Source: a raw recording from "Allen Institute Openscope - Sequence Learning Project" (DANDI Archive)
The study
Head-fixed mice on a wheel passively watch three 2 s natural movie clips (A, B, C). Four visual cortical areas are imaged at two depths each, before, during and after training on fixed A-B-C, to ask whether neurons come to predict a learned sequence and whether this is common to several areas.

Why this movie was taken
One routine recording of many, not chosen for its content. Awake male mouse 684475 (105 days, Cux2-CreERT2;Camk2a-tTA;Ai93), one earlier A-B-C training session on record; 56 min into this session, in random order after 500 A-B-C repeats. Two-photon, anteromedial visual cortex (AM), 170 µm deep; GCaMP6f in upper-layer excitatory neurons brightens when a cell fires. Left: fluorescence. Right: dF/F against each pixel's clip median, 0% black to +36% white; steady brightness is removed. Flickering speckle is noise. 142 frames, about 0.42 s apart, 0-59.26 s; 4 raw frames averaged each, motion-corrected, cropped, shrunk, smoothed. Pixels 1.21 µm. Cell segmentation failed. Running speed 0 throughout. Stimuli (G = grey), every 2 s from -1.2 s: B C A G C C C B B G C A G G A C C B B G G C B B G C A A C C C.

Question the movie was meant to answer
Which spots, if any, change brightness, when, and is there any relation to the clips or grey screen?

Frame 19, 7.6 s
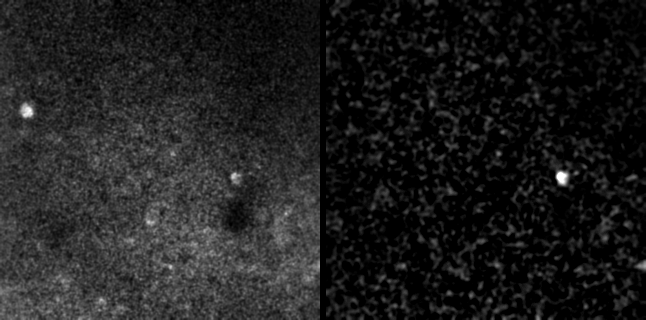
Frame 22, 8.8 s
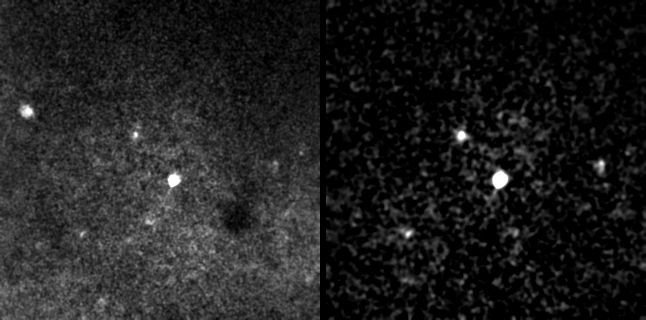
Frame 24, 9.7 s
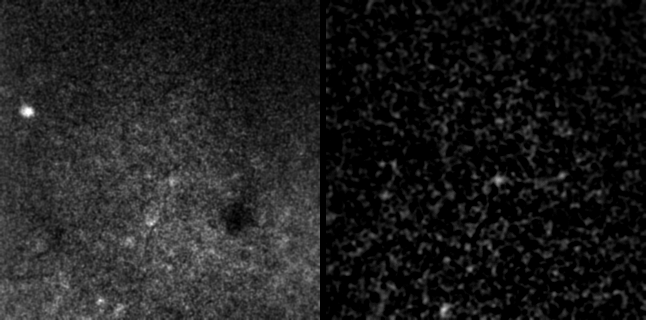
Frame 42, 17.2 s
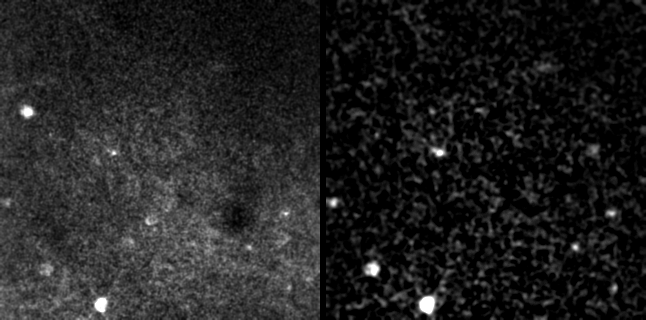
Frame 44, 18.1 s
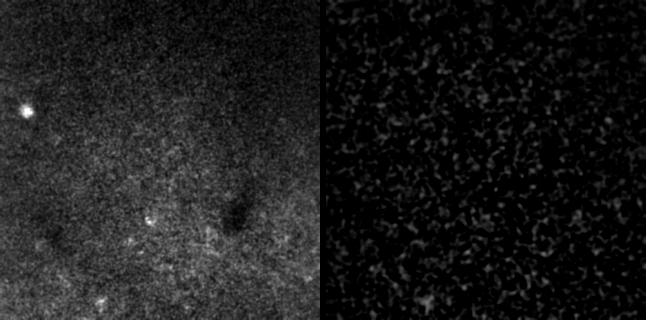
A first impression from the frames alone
Early-C neuron fires only when C follows grey. The notes call this cell's early-C response unreliable. Sorting the Cs by what came before gives a sharper rule. Its four clear bursts (7.6, 19.3, 41.6 and 49.6 s) fall in exactly the four Cs preceded by grey. In the Cs that follow B, A or C it is dark or marginal (faint at 1.3 and 9.2-9.7 s). The last C is seen only for its first 0.5 s, so I leave it out. Among 11 Cs, a chance match of four bursts to the four grey-preceded ones would be 1 in 330, although the split was chosen after seeing the data. Grey onset alone is not the trigger, because firing comes 0.5-0.8 s into C and the one clear grey-to-A change has no reported burst from it. A likely explanation is that a preceding movie adapts or suppresses the cell or its inputs, and 2 s of grey lets them recover. Context gating tied to C would also fit. The apparent failures would then be history dependence, which matters in a study of sequence prediction.

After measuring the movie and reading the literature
Neuron answers clip C mainly after grey screen
In one minute of recording, one mouse visual-cortex neuron fired strongly at the start of movie clip C in 4 of 4 cases after a blank grey screen and in 0 of 7 after another clip, but three days earlier it fired once in 10 Cs that followed a clip, and the cause was not tested.

What could not be tested comes first. This minute has one grey-A trial and no grey-B, no eye data, and no second day with grey for this cell. The cause is therefore inferred.

The observation holds. A neuron just above the vessel burst early in C in 4 of 4 Cs that followed grey (z 8-13, about 25-40% dF/F) and gave no strong burst in 7 of 7 complete Cs that followed a movie (at most z 3.3). The spot is the same in all four bursts, the image was equally sharp in failed trials, and averaging skipped no raw frames.

It is unlikely to be a pick among many. Among 330 labelings of the 11 Cs, 3 give any of 41 active spots a perfect split. Four failures are C-C repeats, however. Without them it is 4 of 4 against 0 of 3, and 2 of 35 labelings do as well.

A late-C neuron nearby supplies the control. It fired in all six measured Cs that followed A or C, where the target was silent or weak. C was on screen and the plane was in focus. Repetition of C alone is also insufficient: at 28.8 s C followed A, 8 s after the last C, and the cell stayed silent.

Two claims of the reader need narrowing. 'Only' is too strong. The same field was imaged three days earlier during fixed A-B-C (r about 0.8), and at the predicted place a cell fired in 1 of 10 Cs after B (z 9.7). One event in early C, a window holding 20% of frames, does not by itself prove a kept preference. Latency also does not exclude a grey-to-movie response, since in 2 of 4 trials the rise is present by 0.34-0.39 s. One weak grey-A response (z 2.8) is all that argues for C specificity.

A second early-C neuron is ordered the same way, but barely (2.9 vs 2.8). Three days earlier its largest response was in B, so it is weak support. Both early-C cells shared the one successful trial at 36.8 s, which fits a state or gaze factor. Across five movies, an early-response bias toward clips after grey depends on the cut and loses significance without the main movie. Look-alikes exist in 2 of 4 other grey-containing movies, with few trials and one clear exception.

Adaptation or suppression by preceding movies, recovering in grey, is my best guess at about 50%. A non-specific transition response (25%) and state or chance (17%) remain. Adaptation over seconds is known in mouse V1 (PMC3789212). What is left as new is one AM neuron and its 4 of 4 vs 0 of 7 split. The full random block would settle it.

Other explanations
1. Grey-to-movie transition response, not specific to C (25%). For: rise by 0.34-0.39 s in 2 of 4. Against: 1 of 1 grey>A gave only z 2.8; one burst in B>C without grey. With n=1 it is not excluded.

2. Learned or expectation gating: C suppressed when it follows its trained predecessor, released after grey (8%). For: 1 of 10 B>C during A-B-C. Against: 0 of 2 in A>C, an order violation. Adaptation predicts both.

3. State, pupil or gaze fluctuation, or chance (17%). For: both early-C cells fired in the same B>C trial at 36.8 s, 1 of 10; rule chosen after seeing the data; non-repeat look-elsewhere is 2 of 35. Against: running 0 throughout; late-C dissociation; 3 of 330. No eye data here, so untested.

4. Repetition suppression by C alone: can explain the 4 C>C failures, not the 2 A>C failures.

5. Artefact of projection, averaging or excerpting (<1%). Single plane, no projection. Averaging 4 frames leaves no gaps. The right-panel median cannot create bursts, which are visible in raw fluorescence. The excerpt of 59 s does limit the sample and lacks grey>B; it cannot make the bursts but could make a probabilistic rule look strict.

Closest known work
Nearest opened: PMC3789212 (passages read). Contrast adaptation in mouse V1 neurons with gratings, including 2 s contrast ramps separated by 2 s of grey. Same: a few seconds of preceding stimulation changes a neuron's response, with pattern specificity studied. Differs: V1 electrophysiology, gratings. Left as new: one AM neuron, natural clips, a 4 of 4 vs 0 of 7 split by grey before the clip.

PMC8295255 (opened, passages): adaptation under natural movies in rat visual areas. Differs: no test of the preceding clip in the passages read.

PMC10849505 (opened, passages): trained ABCD gratings, mouse V1 L2/3, with 800 ms grey between sequences; omissions, not substitutions, gave error signals. Differs: gratings, no random natural clips.

PMC10724159 (not opened; abstract): power-law adaptation of V1 populations to stimulus statistics.

PMC7043888 and PMC11787536 (not opened; openings): natural-image change detection and omissions.

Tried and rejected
- Focus or motion loss in failed trials: rejected.
- One common gain as sole cause: weakened by the late-C cell, not closed.
- General boost after grey in this movie: C ROI-trials above z 5 were 7.9% after grey vs 3.1% after movies, but A was 7.3% in both.
- Time since last C alone: does not fit A>C at 28.8 and 54.8 s.
- Early-versus-late population effect as a firm result: withdrawn, since it depends on the cut and is not below 0.05 without the main movie.
- Single-cell indices in other movies: many rest on 2 grey trials, and selection biases them positive (shuffle mean 0.16).
- Opposite rule in this movie: no ROI.

